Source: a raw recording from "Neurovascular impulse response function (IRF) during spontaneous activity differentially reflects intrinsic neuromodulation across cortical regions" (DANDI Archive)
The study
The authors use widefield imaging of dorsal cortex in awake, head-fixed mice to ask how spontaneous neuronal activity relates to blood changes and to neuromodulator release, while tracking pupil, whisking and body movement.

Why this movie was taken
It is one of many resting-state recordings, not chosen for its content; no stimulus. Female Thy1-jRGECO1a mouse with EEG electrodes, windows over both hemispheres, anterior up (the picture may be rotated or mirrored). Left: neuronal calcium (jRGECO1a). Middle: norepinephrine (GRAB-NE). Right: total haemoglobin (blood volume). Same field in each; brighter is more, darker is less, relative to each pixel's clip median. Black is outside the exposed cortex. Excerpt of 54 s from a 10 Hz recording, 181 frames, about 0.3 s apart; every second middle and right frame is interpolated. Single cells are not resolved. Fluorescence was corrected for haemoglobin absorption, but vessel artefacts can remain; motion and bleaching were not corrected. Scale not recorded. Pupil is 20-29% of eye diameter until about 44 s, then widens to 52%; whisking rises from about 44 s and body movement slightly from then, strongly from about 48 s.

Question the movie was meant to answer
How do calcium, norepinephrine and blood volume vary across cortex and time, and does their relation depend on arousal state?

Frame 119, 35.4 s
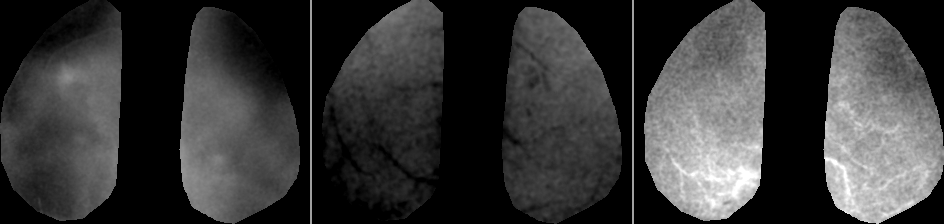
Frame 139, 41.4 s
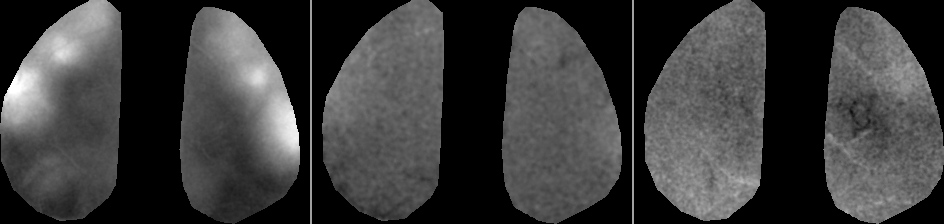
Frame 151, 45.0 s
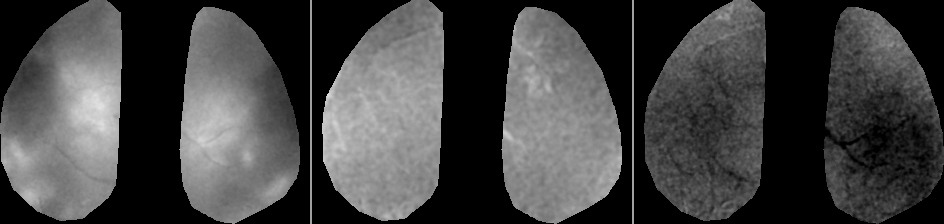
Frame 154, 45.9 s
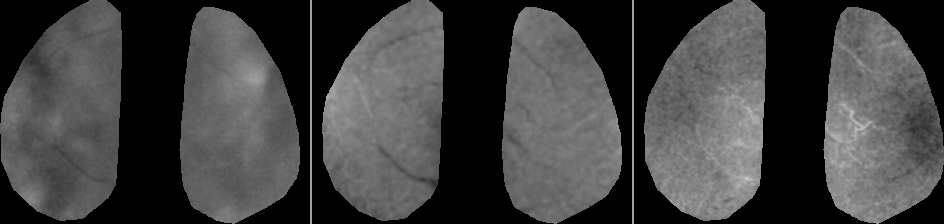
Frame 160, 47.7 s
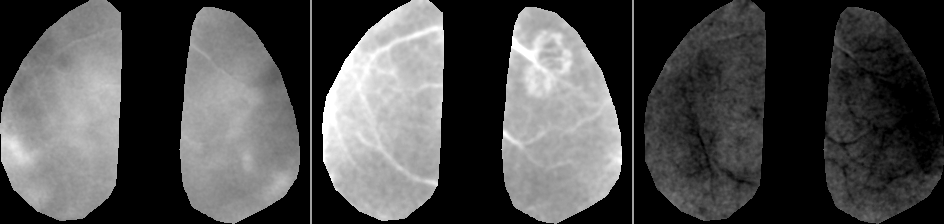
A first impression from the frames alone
Two interleaved vessel trees fill and empty out of step, as arterioles and venules might. Seen: the winding branch stands out at 36.9 s. By 38.4-39.9 s it has faded and a smoother, straighter forked vessel is raised instead. At 41.4 s the winding loop is depleted while the forked vessel beside it is still raised, and its lower limb stays faintly raised at 43.2 s. At 44.7-45.0 s the forked vessel is itself strongly depleted. At 45.9 s the winding branch is the brightest vessel. Established: pial arterioles change calibre actively and fast, while veins follow slowly and mainly after sustained dilation. Inference: the winding tree is arteriolar and the smooth tree venous, with the venous side lagging by seconds in the drowsiest stretch and emptying as arousal starts. The notes treat vessels as one population, so a 'depleted' region may be only its arterial side.

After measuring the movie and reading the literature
Smooth forked brain vessel trails a winding one
In one 54-second recording of a drowsy mouse, a smooth forked surface vessel that looks like a vein filled and emptied about a second after winding vessels that look like arteries, a delay also seen in two of four other recordings tested and in keeping with known artery and vein behaviour.

What could not be tested comes first. Nothing here shows which vessels are arteries or veins: the clips hold no saturation or reflectance image. Images could not be registered, and timing is limited to 0.6 s.

What is seen is that, in the right-hand hemisphere of one clip, winding branches and a smooth forked vessel keep different time. Four of four winding-to-fork pairs are delayed by 0.6-0.9 s, while pairs within either set are at zero. With image-shift terms included, the fork trails by 0.8 s. While the mouse is still, the fork resembles a smoothed copy of the winding trace. The first reader's sequence holds at five of six dated points; the lower limb was not raised at 43.2 s. Opposite signs are rarer than chance, so the trees are out of step by a lag, not opposed.

The evidence does not extend to all smooth vessels. A large anterior one shows no clear lag and is anticorrelated with a winding branch. An unsupervised lag map did not pick out the fork. Of four other movies tested, two repeat the delay, one is unclear and one shows none; the two positives have strong motion or an ambiguous phase.

The best reading is arterioles leading and veins following, at about 0.75 for this fork. The fork reaches the medial edge, and winding vessels move with the surrounding tissue, but identity remains inference. A falling surround may exaggerate how raised the fork appears at 41 s.

Two parts of the first reading should be narrowed. The delay is not tied to drowsiness: it is present before, during and after, and is longer in a more aroused recording of the same mouse. And the fork does not empty with arousal: it dips at one true sample, 45.0 s, then refills. The dip resembles the early draining-vein drop at locomotion onset in PMC11931294, yet it is a single event, does not recur clearly at 48 s, and coincides with edge pairs in calcium. Movement or focus may account for much of it.

Arterial lead, venous lag and the early venous dip are already published. The source paper could not be opened; its abstract does not mention vessel classes. What remains is a caution: total haemoglobin here mixes vessels with different timing. A decisive test would classify vessels by saturation at 10 Hz, register frames and average many whisking onsets.

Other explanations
1. In-plane motion. FOR: calcium shows paired bright and dark edges along the fork at 45.0 s and a rise there (stem z 3.8, upper limb 2.7, winding 1.4); body movement already averages 1.5 against 1.1 mV in 44-46 s. AGAINST at 36-43 s: body movement at baseline, shift scores z at most 1.8. About 0.05 for the 36-43 s lag; about 0.4 for much of the 45.0 s dip.
2. Focus or axial movement, which changes the contrast of an absorbing vein as a whole and is not removed by shift regressors. Untested. About 0.3 at 45.0 s; low while still, though the slow contrast rise over 0-43 s in all smooth segments (0.006-0.010 uM/s, r 0.43-0.56) could be focus drift.
3. Subtraction effect: the fork looks raised because tissue around it falls from about +1.4 to -1.2 uM between 37.8 and 43.2 s. AGAINST as full account: fork contrast correlates positively with background at +0.6-0.7 s (r=0.56). A part is possible; about 0.1 alone.
4. Two arterial territories or non-vein vessels with different timing. Not excluded without saturation; spatially separate winding branches stay at zero lag. About 0.1.
5. Noise or display: below 0.02 for the fork in this clip (p<0.001).

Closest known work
Nearest: PMC11931294 (opened), widefield haemoglobin imaging in awake mice with arteries and veins chosen by hand, draining veins guided by PCA. Arteries peak largest and earliest; midline draining veins show a fast early haemoglobin decrease at locomotion onset (2,343 events, 40 mice). Same: method, compartments, order, early venous dip. Differs: locomotion-triggered averages rather than a single drowsy-to-aroused clip with norepinephrine.
PMC12361817 (opened): laser speckle in awake mice at rest; vasomotion starts in arterial walls and reaches veins 0.33 +/- 0.58 s later. Same: spontaneous artery-to-vein delay. Differs: flow, not volume.
PMC12715225 (passages): anaesthetised rat vasomotion; total haemoglobin follows arteries, deoxyhaemoglobin follows midline draining veins.
PMC8802326 (passages): veins dilate slowly over tens of seconds, arteries within a few, veins passively. It cites Huo et al. 2015 (PMC4330110, PMC4555186), not available, known by title only.
PMC7758068 (passages): the optical signal mixes arteries, veins and capillaries; large swings in sleep.
Left as new: only that it is visible at rest in single unaveraged total-haemoglobin frames of this dataset. No new biology.

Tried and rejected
Projecting the other movie's shift pattern onto this one explained 0.9% of variance here, but the two images aligned at only r=0.63, so it cannot clear 45.0 s of movement. A pixel lag map against local background gave mostly zero lag in all six movies and did not separate the fork here; this unsupervised test did not support the claim, though low-correlation pixels were masked and background leaks in. Opposite-sign counting rejected antagonism. Windowed lags did not support a drowsiness-specific delay. Not run: tree lag in rec_16137776, the other hemisphere's trees, saturation, registration, 10 Hz lag.
Could processing produce it? Interpolation was avoided by using true samples only. Clip-median subtraction makes 'raised' and 'depleted' relative, and smoothing mixes vessel and tissue at crossings, which pulls lags towards zero rather than creating one. Surround subtraction can create apparent contrast (rival 3). A 54 s excerpt holds few cycles, and trees were drawn after seeing the data.

